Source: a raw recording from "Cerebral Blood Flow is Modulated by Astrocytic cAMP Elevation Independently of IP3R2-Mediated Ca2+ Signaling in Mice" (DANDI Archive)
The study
Astrocytes wrap the brain's blood vessels. The authors ask whether raising cAMP in mouse cortical astrocytes changes vessel diameter, and whether calcium release through IP3R2 is needed. bPAC, a bacterial enzyme that makes cAMP under blue light, is expressed in astrocytes by AAV. Control mice, IP3R2 knockouts, startle and whisker stimulation serve as comparisons.

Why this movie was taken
It is one of several recordings of bPAC and control mice given a 25 ms blue-light pulse; it was not chosen for what it shows and may be uneventful. Female C57BL/6J bPAC mouse, 10 weeks, ketamine-xylazine anaesthesia; somatosensory cortex from above, one-photon macroscope. Albumin-mScarlet labels plasma, so surface vessels are bright; neither cAMP nor calcium is shown. Left: fluorescence. Right: smoothed change from the first 18 s, -5% (black) to +5% (white), mid-grey none. Bright lines along both walls mean widening, dark lines narrowing; one bright and one dark wall means movement. Slow, even brightening of all vessels can come from background bleaching. Clip 0-119.2 s, 150 frames, 0.8 s apart, each averaging 4 raw frames. Pulse expected at about 19 s, but not stored or clearly visible. Sideways shifts and broad brightness changes were corrected. Scale not recorded.

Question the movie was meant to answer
Do the surface vessels change in diameter or brightness after the light pulse, and if so which, when and in what direction?

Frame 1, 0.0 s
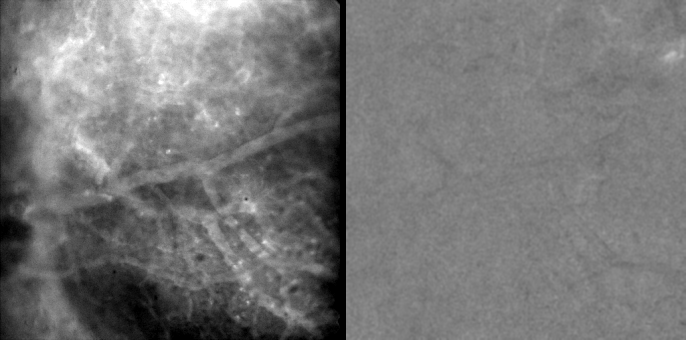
The pial vessels on the surface of the somatosensory cortex are at rest here, before the expected light pulse, with albumin-mScarlet filling their plasma. A long trunk crosses the cortex and gives off finer branches, and a broad, blurred vessel, perhaps a large vein, runs along one edge. The haze between them probably comes from plasma in out-of-focus vessels and the capillary bed.

Arteriole diameter is set by the tone of smooth muscle in the wall, while veins, with little muscle, mostly change passively. Astrocyte endfeet ensheathe vessels within the cortex and form the glia limitans beneath the pial ones, so they can release vasoactive signals, K+ or arachidonic acid products for example, close to the muscle. Light-activated bPAC will raise cAMP in astrocytes, testing whether that alone alters vessel calibre. Ketamine-xylazine itself influences tone, since xylazine is an alpha-2 agonist.

The vessels are close to their baseline average: the change map is nearly flat. Faint dark lines along the trunk and a lower branch suggest they are marginally narrower than their 18 s mean, from slight spontaneous tone fluctuation or residual movement. A bright patch near the far edge is the strongest point of a brighter small vessel, which probably carries fewer red cells at this moment. Artery and vein cannot yet be separated with confidence.

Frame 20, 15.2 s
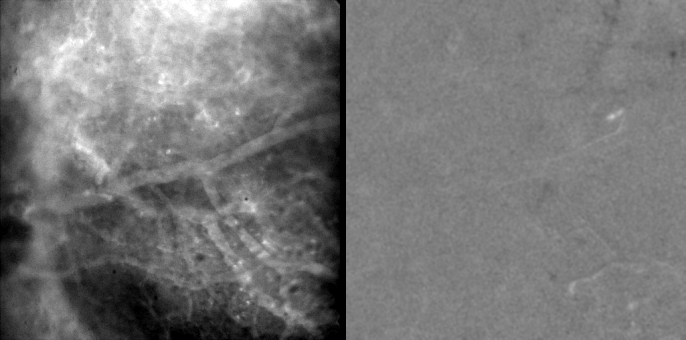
Arteriolar tone is cycling on its own before the expected pulse: the trunk and its branches narrow and then widen together. Both trunk walls move inward by 8-11 s, leaving it about 2% narrower than its 18 s mean, then outward, to about 2% wider by 15.2 s. The side branch and a lower branch follow. One bright edge looks stronger than the other at 15.2 s, but the walls move in opposite directions, so this is a change of width rather than sideways movement. The trunk is therefore probably a pial arteriole in vasomotion, driven by smooth-muscle calcium; in anaesthetised mice, cortical arterioles cycle near 0.1 Hz while venules hardly do (PMC10942987).

In the bright upper cortex, faint dark and bright packets creep along a fine, curved vessel at about half a trunk width per second, probably clusters of red cells separated by plasma, so flow there is already slow.

A compact spot beside the side branch brightens at 14.4-15.2 s, perhaps where plasma has begun to displace red cells. Vessels near the far upper edge turn slightly darker instead.

If the pulse comes at about 19 s, astrocytic cAMP is not the cause, and later responses must exceed this resting variability.

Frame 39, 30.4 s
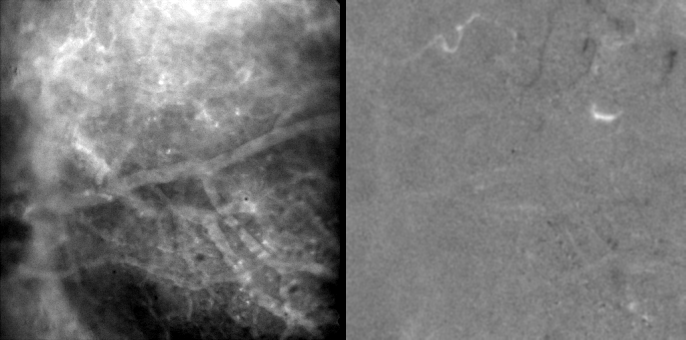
Flow in two microvessels is faltering, while the trunk keeps cycling. Beside the trunk's side branch, plasma fills a short, hooked length: the signal lengthens from 16.0 s and has turned the bend by 19.2 s. Plasma has probably displaced red cells, which exclude albumin, and few seem to be re-entering, perhaps because of a stall. It began before the expected pulse, so bPAC is unlikely to have triggered it.

In the upper cortex, the last dark packet of red cells passes along the fine, winding vessel near 17 s, and a plasma-filled stretch opens behind it at 18.4 s. Packets on the adjoining path slow to less than half their earlier speed by about 20 s and have almost stopped by 28-30 s. This favours altered red-cell flow over dilation. It appeared just before the expected pulse, whose exact time was not stored.

A wider vessel beside this path begins to darken, and some vessels near the far upper edge darken further while a neighbour brightens at 23-26 s.

The trunk narrows back by 24-26 s, then both walls brighten along its length at 28.0 s, as it widens by about 3%, fading by 30.4 s. This matches the pre-pulse cycle in form and size, so no sustained, widespread dilation is evident about 11 s after the expected pulse.

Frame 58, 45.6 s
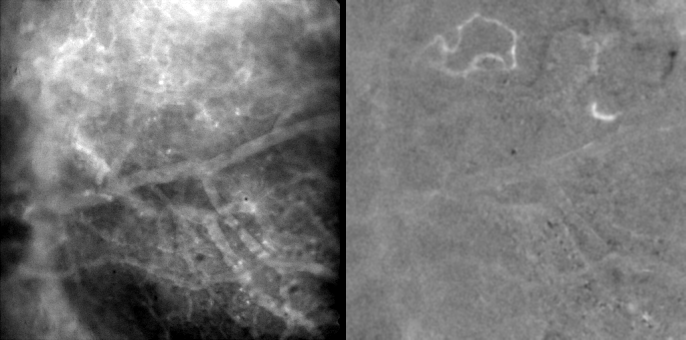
Plasma is replacing red cells along a connected loop of microvessels in the upper cortex, probably capillaries, as flow in part of it reverses. On the outer limb, packets had crept upward before stopping; from about 30 s they drift slowly back down, at under a quarter of a trunk width per second, and a plasma front follows from 32.8 s. An arching branch brightens faintly and lapses, then joins that limb at 40.8 s, and by 45.6 s the path has nearly curved back to its start. Such creeping packets show red-cell redistribution rather than local dilation, and a reversal suggests that pressure at the two ends of the limb has become nearly balanced, perhaps because resistance rose at a branch point. It follows a slowing that began around or before the expected pulse time, so one loop cannot implicate cAMP.

The hooked vessel remains plasma-filled, consistent with a lasting stall. The wider vessel beside the loop stays slightly dark. Darkening near the far upper edge fluctuates without clearing.

The trunk widens by about 2.5% at 35-38 s, returns close to baseline by 42 s and widens by about 3% at 45 s, with both walls moving outward. These swings are no larger than a normal vasomotion cycle and neither persists.

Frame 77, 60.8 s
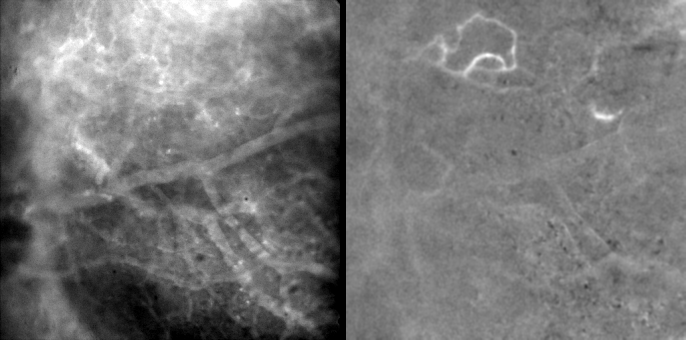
Red cells are still being redistributed among the small vessels of the upper cortex, and plasma now fills the loop's inner arch more completely. The arch dims at 48.0 s, then brightens from its outer end by 50-53 s and stays bright, so plasma now advances from the outer limb into the arch and few red cells follow. A fainter branch leaves the loop's lower junction from 50.4 s and waxes and wanes, as if red cells still pass through it intermittently.

The hooked vessel's upright limb fades by 56.0 s while the other limb stays bright, so red cells have probably re-entered part of it. Near the far upper edge, one dark segment weakens by 60.8 s while another, dark since earlier, persists, perhaps as red cells are routed differently.

The trunk continues its vasomotion: both walls draw in at 48-50 s, to about 1% below baseline, move out to about 3% above it at 52.8 s, ease by 57 s and widen again at 60.8 s. The lower branches swing with it, which fits one arteriolar tree sharing its tone. About 42 s after the expected pulse, no sustained trunk dilation is evident.

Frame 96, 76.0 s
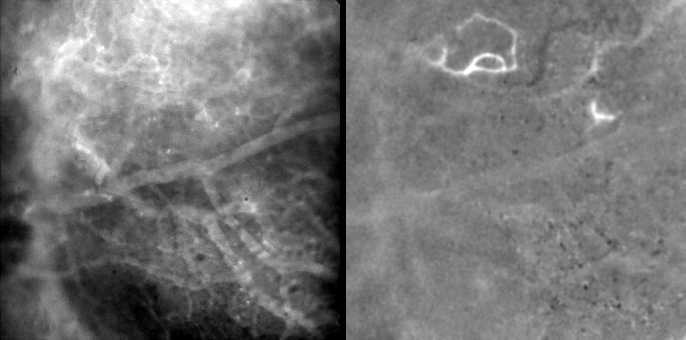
Red cells appear to be redistributing between neighbouring microvessels. Beside the plasma-filled loop, the wider vessel, slightly dark earlier and easing near 59 s, darkens again from about 64 s. By 76.0 s the darkening is at its strongest and curves toward the far upper edge, so it is either carrying more red cells or narrowing; a single dark band cannot separate these. Red cells diverted from the loop could contribute, as a few neighbours of stalled capillaries gain flux in mouse cortex (PMC12340613), but no connection is visible.

Within the loop, plasma fills the limb beneath the inner arch from 63.2 s, while the faint lower branch disappears by 65.6 s and part of the opposite side fades, probably as red cells return there. The hooked vessel's upright limb brightens again from about 62.4 s, so red-cell re-entry was temporary. A fine curved vessel between the trunk and the broad vessel holds plasma at 64-71 s and fades by 76.0 s. A vessel near the far upper edge, dark earlier, now brightens with its descending branch.

The trunk narrows to about 1% below baseline at 70-72 s and is about 2% wider by 76.0 s, continuing its cycle. Its lumen also brightens slowly, from background bleaching or more plasma. This patchy mix argues against a uniform cAMP response.

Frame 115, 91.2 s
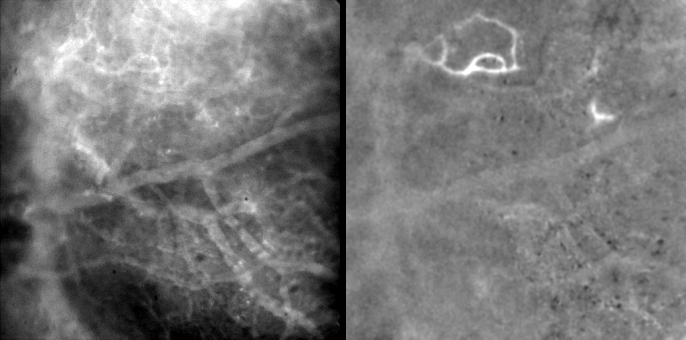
Red cells are still entering and leaving individual microvessels, now in brief bouts. In the loop, a short train of red cells passes through: the corner between outer limb and inner arch goes dark at 84.0-84.8 s, with the nearby end of the outer limb and the limb beneath the arch; the arch dims at 85.6 s, and the limb beyond it at 86.4 s. Plasma refills each part behind the train, completely by 87.2 s. This order shows red cells entering at the corner and flowing through the arch toward its far side, so the loop is still open and sluggishly perfused. A short spur at the corner then fills briefly with plasma at about 88.8 s, and may be the vessel that supplies it.

The fine curved vessel between the trunk and the broad vessel fills with plasma again by 78.4 s, peaks near 80.8 s, nearly vanishes by 83.2 s and weakly returns at 86.4 s. Such reversals fit passing plasma-rich gaps better than sustained dilation. The wider dark vessel beside the loop partly recovers, and beneath the loop a bright line runs beside a dark one. The hook stays filled.

The trunk narrows to about its baseline width at 83-86 s and is about 2% wider at 89-91 s, so vasomotion continues about 72 s after the expected pulse without sustained dilation.

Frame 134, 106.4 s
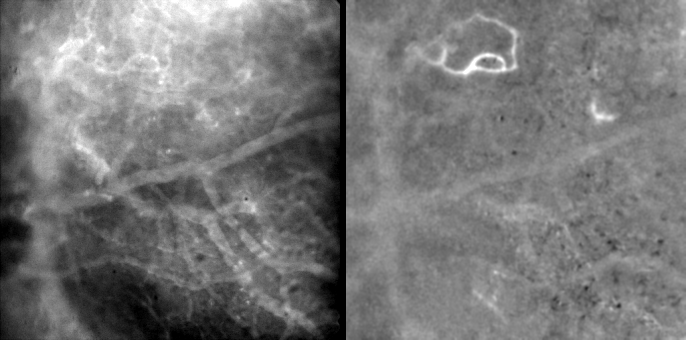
Most of the disturbed microcirculation is holding steady, while brief plasma-filled bouts continue elsewhere. The loop keeps its main path and inner arch bright, so few red cells are probably passing. Only its far end flickers, with a side limb brightening near 99.2 s and then weakening. The wider dark vessel beside the loop darkens again near 95-98 s and then recovers in its upper part, while its lower part and the dark line beneath the loop persist. A short extra limb at the hook, faintly filled before, is brightest near 95 s and gone by 101.6 s, suggesting that a plasma gap entered a neighbouring segment while the hook stayed filled.

Fine vessels in the dark lower cortex, only faintly bright at 96.0 s, light up by 106.4 s, again more like altered red-cell content than dilation.

The trunk is about 3% wider than baseline near 92 s, narrows by about 4% to just below baseline at 94-96 s as both walls draw in, recovers slightly by 104 s and is narrow again at 106.4 s. Between the walls its plasma signal keeps rising smoothly, so the slow brightening, from bleaching or slightly more plasma, is separate from the changes in width. About 87 s after the expected pulse, tone is still cycling and no lasting diameter response is evident.

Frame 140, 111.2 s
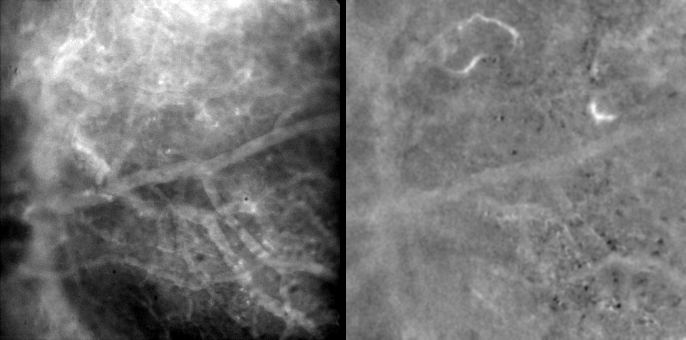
Red cells are re-entering the long-lived plasma loop and clearing much of its plasma within a few seconds. The whole path stays plasma-filled until 108.0 s. The corner where the outer limb meets the inner arch weakens at 108.8 s and is lost by 109.6 s. From there the loss runs both ways, up the outer limb and back along the arch and the limb beneath it, while the small side limbs at the opposite end also fade. By 111.2 s only the upper arc and the limb beyond the arch remain bright.

Red cells also entered at this corner during the brief passage at 84-86 s, so it is probably an inlet. This time they continue up the outer limb, the direction in which packets crept before the loop first filled with plasma. A lodged cell clearing or a shift in upstream pressure could explain it. Such a directional front strengthens the red-cell explanation over dilation.

The hook stays filled, so the release is local, and the fine lower vessels lose some of their brief plasma signal. The trunk widens to about 2% above baseline at 109.6-110.4 s and eases by 111.2 s, another ordinary vasomotion swing over its slow brightening. Coming about 92 s after the expected pulse, this release cannot be tied to cAMP.

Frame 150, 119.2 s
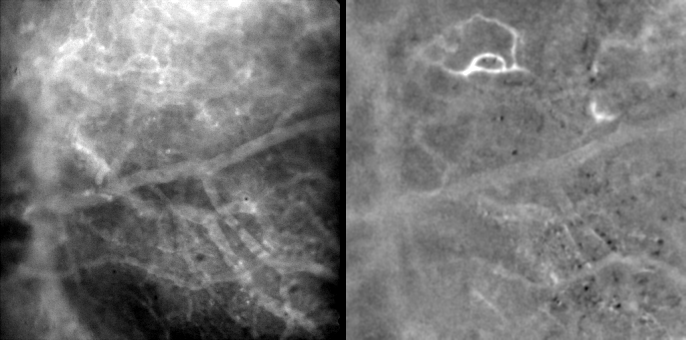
Red cells refill almost the whole upper loop and are then displaced by plasma again. The limb beyond the arch loses its plasma signal by 113.6 s, and the red-cell front continues up the outer limb into the upper arc, which is nearly lost by 116.8 s. The upper arc then reappears at 117.6 s, the outer limb, both limbs of the arch and the corner spur at 118.4 s, and the limb beyond the arch by 119.2 s. Refilling within about 2 s shows that flow can be quick here, favouring intermittent exclusion of red cells at an upstream branch over a lasting blockage. In mouse cortex a subset of capillaries stalls repeatedly (PMC10495839). The order suggests that red cells climb the outer limb from the corner and plasma then comes back down it from the arc, so flow in the limb probably reverses again, although the spur could also supply plasma.

A fine branched vessel joining the trunk near the broad vessel brightens weakly from 116.8 s, and fine lower vessels brighten again. The hook stays largely filled.

The trunk widens from near baseline at 112 s to about 3% above it by 119 s, with its lower branches, close to the height of its earlier swings. By about 100 s after the expected pulse, this recording shows spontaneous vasomotion and local red-cell redistribution but no clear cAMP-linked diameter change.

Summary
Smooth-muscle tone sets arteriole diameter, and astrocytes can influence it through vasoactive signals released near the vessel wall. Throughout the movie the trunk and its branches narrow and widen together by about 2-3% around their early mean, every 8-16 s, with both walls moving. The cycle is present before the expected pulse (narrow near 10 s, wide near 16 s) and later peaks near 28, 37, 46, 54, 61, 77, 91 and 119 s. This is vasomotion, so the trunk is probably a pial arteriole; the body of the broad vessel does not follow it and is probably a vein.

In microvessels, plasma signal depends on how many red cells pass, because red cells exclude albumin. A hooked microvessel filled with plasma from about 15 s and stayed largely bright. In a loop in the upper cortex, packets crept slowly before the expected pulse, slowed as a plasma-filled stretch opened at 18.4 s, nearly stopped by 28-30 s, then drifted back as plasma spread along the loop. Red cells passed through briefly at 84-86 s, cleared most plasma at 108.8-116.8 s and were excluded again by 119.2 s. A wider neighbouring vessel darkened gradually, most strongly near 76 s, and only partly recovered. The trunk's lumen brightened slowly throughout.

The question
The movie answers this partly. Diameter changes are clear in the trunk and its branches, but they cycle, start before the expected pulse and do not become clearly larger afterwards (peaks about +2.6% before, mostly +2.5 to +3.3% after). Mean width is about 1.5% higher after the pulse, but the 18 s baseline covers barely one cycle, so a small sustained dilation is neither shown nor excluded. The slow brightening is not evidence of dilation: in a control mouse the vessels brightened about twice as much, and its main vessel showed paired-wall changes before the expected pulse too. The strongest brightness changes, in the loop and hook, reflect red-cell content and began before or very close to the expected pulse. Pulse delivery is unconfirmed, cAMP was not measured, and one recording cannot isolate a light effect.

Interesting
1. The upper loop's flow slows, nearly stops and reverses, then red cells return from one corner and are excluded again within seconds. Pressures at its two ends may be nearly balanced, so small changes at a branch, from pericyte tone or a lodged leukocyte, could decide its direction. I am fairly confident of the red-cell movements, but not of the cause. Two-photon line scans with labelled red cells, leukocytes and pericytes would test this, with repeats without light.

2. The trunk and its branches share one vasomotion cycle before and after the expected pulse. Confidence is high that width changes and moderate that the vessel is an arteriole. Longer baselines, smooth-muscle calcium imaging and pulses timed to different phases would show whether astrocytic cAMP alters the cycle.

3. The hook stays bright for over 100 s while its upright limb fades and returns. Most stalls in mouse cortex last under 8 s (PMC10495839), so slow plasma flow is as likely as a complete stall. Confidence is moderate; fast imaging of red-cell flux and diameter would separate these.

